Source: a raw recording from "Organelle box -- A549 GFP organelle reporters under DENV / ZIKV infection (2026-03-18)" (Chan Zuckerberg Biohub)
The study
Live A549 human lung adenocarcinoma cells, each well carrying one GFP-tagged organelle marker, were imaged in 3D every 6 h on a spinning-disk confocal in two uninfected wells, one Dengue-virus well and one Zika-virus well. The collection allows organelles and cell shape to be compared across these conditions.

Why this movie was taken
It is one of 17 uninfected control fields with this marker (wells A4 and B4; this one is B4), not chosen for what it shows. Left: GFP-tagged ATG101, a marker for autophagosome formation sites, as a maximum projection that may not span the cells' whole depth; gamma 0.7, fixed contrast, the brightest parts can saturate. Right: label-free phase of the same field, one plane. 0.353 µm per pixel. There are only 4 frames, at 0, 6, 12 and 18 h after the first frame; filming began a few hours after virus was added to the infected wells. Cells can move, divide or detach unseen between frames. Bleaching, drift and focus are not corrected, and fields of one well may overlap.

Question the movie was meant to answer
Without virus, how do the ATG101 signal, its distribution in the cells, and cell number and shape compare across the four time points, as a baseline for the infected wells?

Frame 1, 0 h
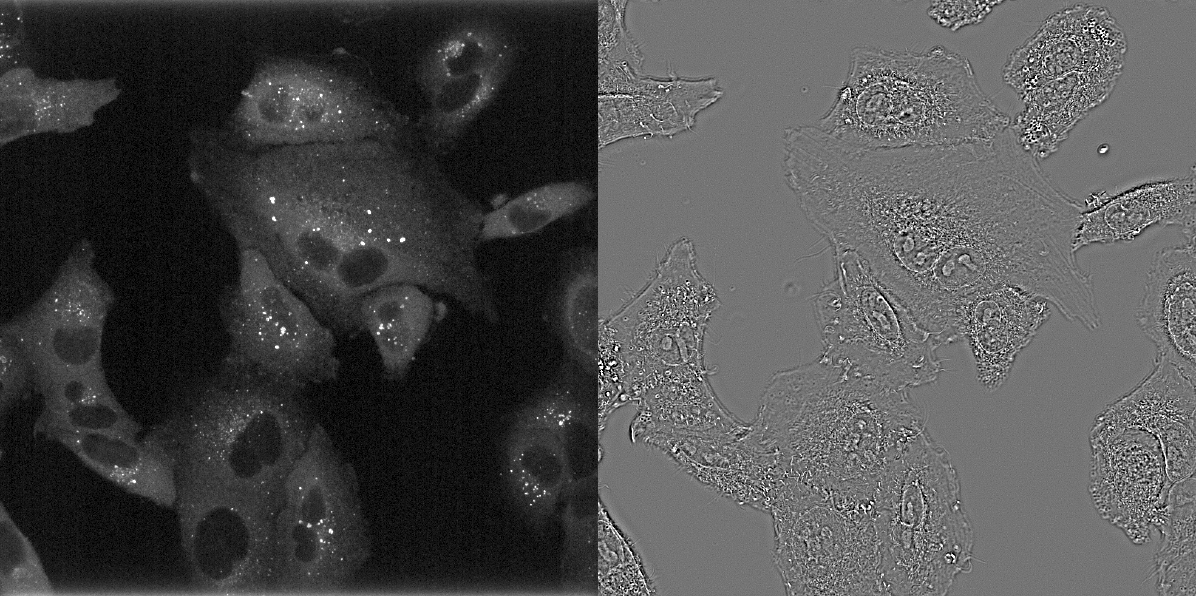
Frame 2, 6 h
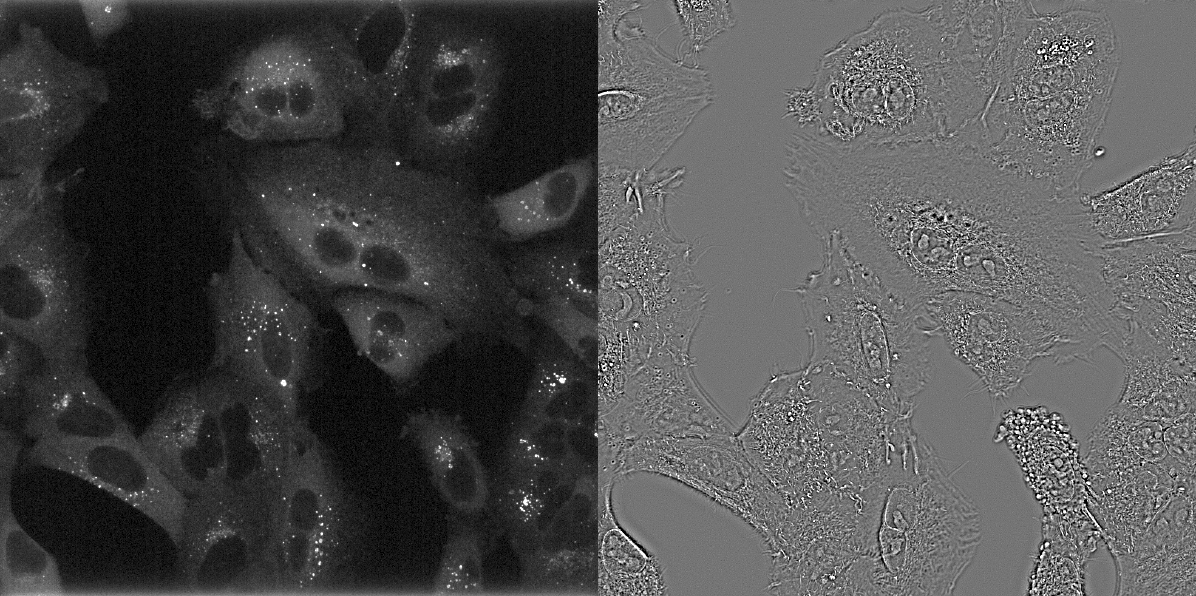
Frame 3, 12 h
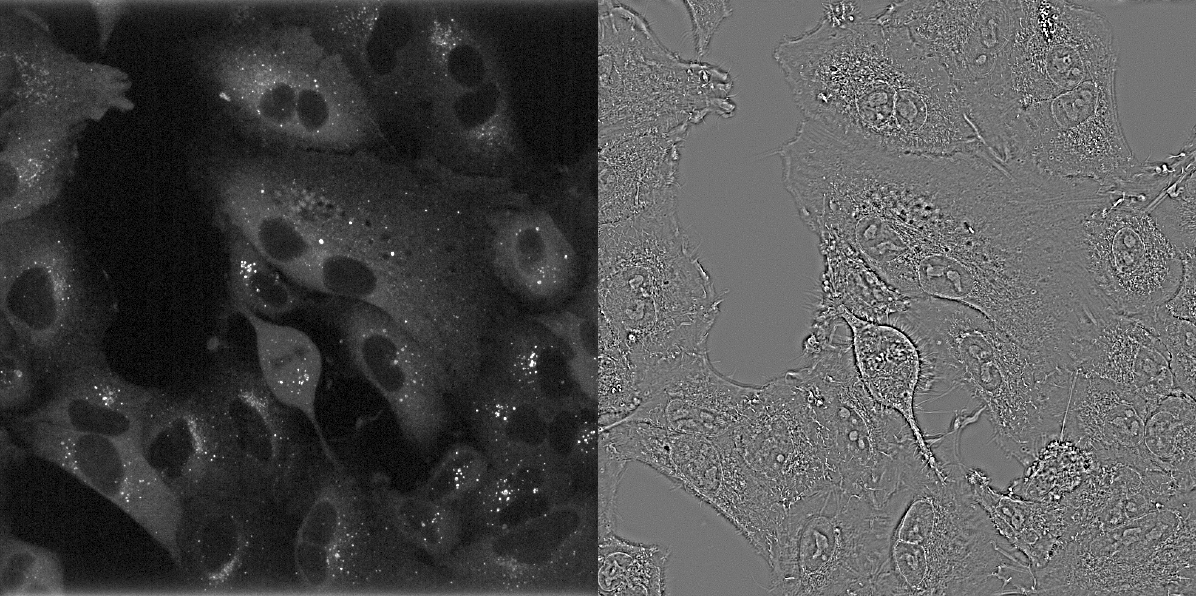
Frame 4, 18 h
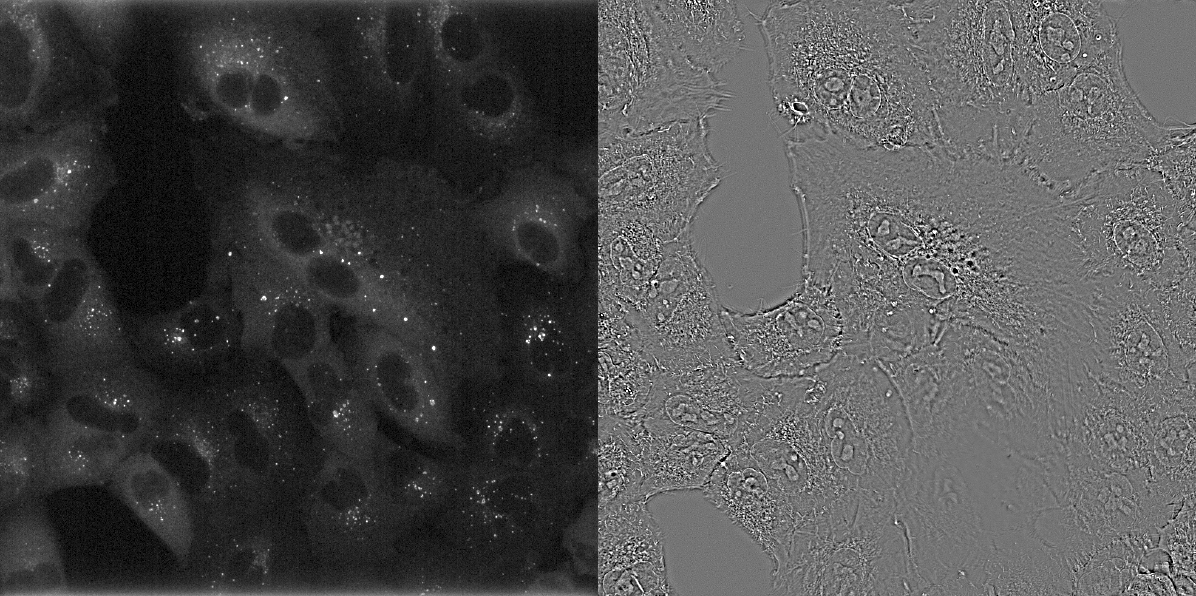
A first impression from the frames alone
Giant cell builds up a cluster of round bodies, some excluding ATG101 and some brighter than the cytosol. Seen: small round spaces excluding ATG101 stand out beside the nuclei at 6 h. At 12 and 18 h a cluster also contains round bodies brighter than the cytosol, and the phase image shows round granules in the same region. They are larger and dimmer than the saturated puncta, so they do not look like ordinary initiation sites. Inference: the dark bodies may be vacuoles or lipid droplets, and the bright ones enlarged lysosomes or autolysosomes, or large ATG101-rich assemblies. The bright bodies could also be two stages of one organelle, or cytosol squeezed between vacuoles.

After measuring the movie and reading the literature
Two kinds of round bodies beside giant nuclei
In one very large, uninfected, two-nucleus lung cancer cell (1 cell, 4 time points), micron-sized round bodies became prominent beside the nuclei by 12 hours, some dark and watery-looking and some dense and greener than their surroundings; what they are was not tested.

What cannot be tested comes first. There is no lysosome or lipid stain, no untagged cell and no z-stack, so the identity of these bodies, and whether their green signal is ATG101 at all, stays open.

What is seen, in one cell of one uninfected field: beside the two nuclei, holes in the green signal are clear at 6 h, and a cluster holding both holes and bodies brighter than their surroundings is clear at 12 and 18 h. The first reader described this correctly. The bright bodies are wider than contrast-matched spots elsewhere in the frame, about 0.9-1.2 µm, vs 0.55 µm for puncta, so they differ from ordinary initiation puncta.

The label-free image adds that the classes differ physically. Bright bodies are phase-bright (z = 1.9, 3.3, 3.9, 4.8 across the frames) and dark bodies phase-dark (z = -2.7, -3.3, -5.8, -4.4). As dense nucleoli are bright in this image, the dark class is most simply fluid vacuoles; lipid droplets would need an inverted sign from defocus.

Build-up holds in a narrow form. Largest groups of broad, phase-bright bodies number 5, 9, 15 and 9 at 0, 6, 12 and 18 h, and three settings agree on a rise to 12 h. Plain spot counts do not rise, there is no further rise after 12 h, and focus was not measured. Elsewhere, 20 frames of five movies reach at most 7 at the standard setting, but 9 at a lower threshold, and up to 14 without the phase requirement; only 12 h stands out under every setting. Dark spots recur in all five movies, with one clear vacuole example checked by eye.

Meaning is inferred. Enlarged lysosomes, autolysosomes or lamellar-type bodies fit the bright class best, about even odds. Cytosol between vacuoles is a serious rival, about 30%: only 9 of 20 bodies at 12 h and 4 of 11 at 18 h are more than 6 px from a dark minimum, and in one set the bodies are no brighter than the cell's brightest cytosol. A maximum projection could produce that picture. Autofluorescence is neither shown nor excluded; three comparisons of 12 with 18 h disagree.

The nearest paper opened, PMC8771840, already ties autophagy to lamellar bodies in lung cells; PMC6922317 shows dense endocytic bodies building up over hours after a drug. What remains new is one unexplained cell. Raw z-slices, untagged A549 and LAMP1 co-imaging would decide.

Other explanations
(a) Cytosol between vacuoles, about 30% for the bright class (raised after the check): would also look brighter and denser than the vacuoles. Only 9 of 20 bodies at 12 h and 4 of 11 at 18 h lie more than 6 px from a dark minimum, and bodies are not brighter than the cell's brightest cytosol on average in one set. Against: compact round shapes, some visibly away from holes at 12 h. The maximum projection could create this appearance by mixing depths; single slices needed.
(b) True ATG101-rich assemblies, or ULK complex on damaged lysosomes, about 12%. Fits dense and green; nothing shows specificity.
(c) Noise, focus or display, under 5%: phase agreement against shifts. Better focus at 12 h could inflate the apparent build-up; focus was not measured.
Separately, for the dark class: lipid droplets, about 20%, would need phase sign reversed by defocus. Dark bodies turning into bright ones: untestable at 6 h spacing. Giant-cell property: the other large binucleate cells viewed by eye in B4_4, A4_1 and DENV_1 lacked the bright cluster, but no systematic count of giant cells was made.

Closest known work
Nearest: PMC8771840 (opened by passages): autophagy drives lamellar body growth in alveolar type 2 cells, and the authors propose lamellar bodies are specialised autolysosomes. Same: lung type-2 lineage link, autophagy-related large bodies. Differs: mouse and primary human AT2 cells, no ATG101, not giant cells. Left as new: only the sight of such bodies with raised signal in a GFP-ATG101 A549 cell, identity unknown.
PMC6922317 (opened by passages): drug-induced lipid-rich late endosomes accumulate about 6-fold over 10 h by label-free imaging in HeLa. Same: dense endocytic bodies over hours. Differs: drug, no autophagy marker.
PMC11249248 (opened by passages): lipofuscin visible in the GFP channel in treated fibroblasts, only at long exposure. Same: green granules. Differs: weak, drug-treated; speaks partly against autofluorescence.
PMC13455339 (opened by passages): paclitaxel-induced giant cancer cells have raised LAMP1, LC3B and p62. Same: giant cells. Differs: drug-treated, other lines, expression data.
PMC9809949 (opened by passages): large autofluorescent spheres, under 0.5% of wild-type HEK293T cells. Same: rare large bodies. Differs: UV excitation, knockout.
PMC6861930 (opened): A549 lysosome study; words searched gave no match.
PMC12187132, PMC5869855, PMC11339336: not opened, openings only; none mentions filled 1 µm ATG101 bodies.

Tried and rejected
Earlier statement that no bright cluster exists at 0 h: withdrawn, direct count gives 5. Earlier statement that many bright bodies lie away from dark ones: narrowed to 9 of 20 and 4 of 11. Plain counts of light and dark spots: no rise. GFP-phase local correlation (0.40, 0.52, 0.68, 0.57 in the zone): peaks elsewhere were mainly cell edges, used only for registration; run stopped in the first DENV movie. A check printed nothing. Generic dim-spot phase score: positive everywhere, not specific. Bleaching comparison: three detection sets disagree. First cluster search used one phase offset for all movies, now replaced by movie-matched offsets (offset for ZIKV_2 was assumed, not measured).

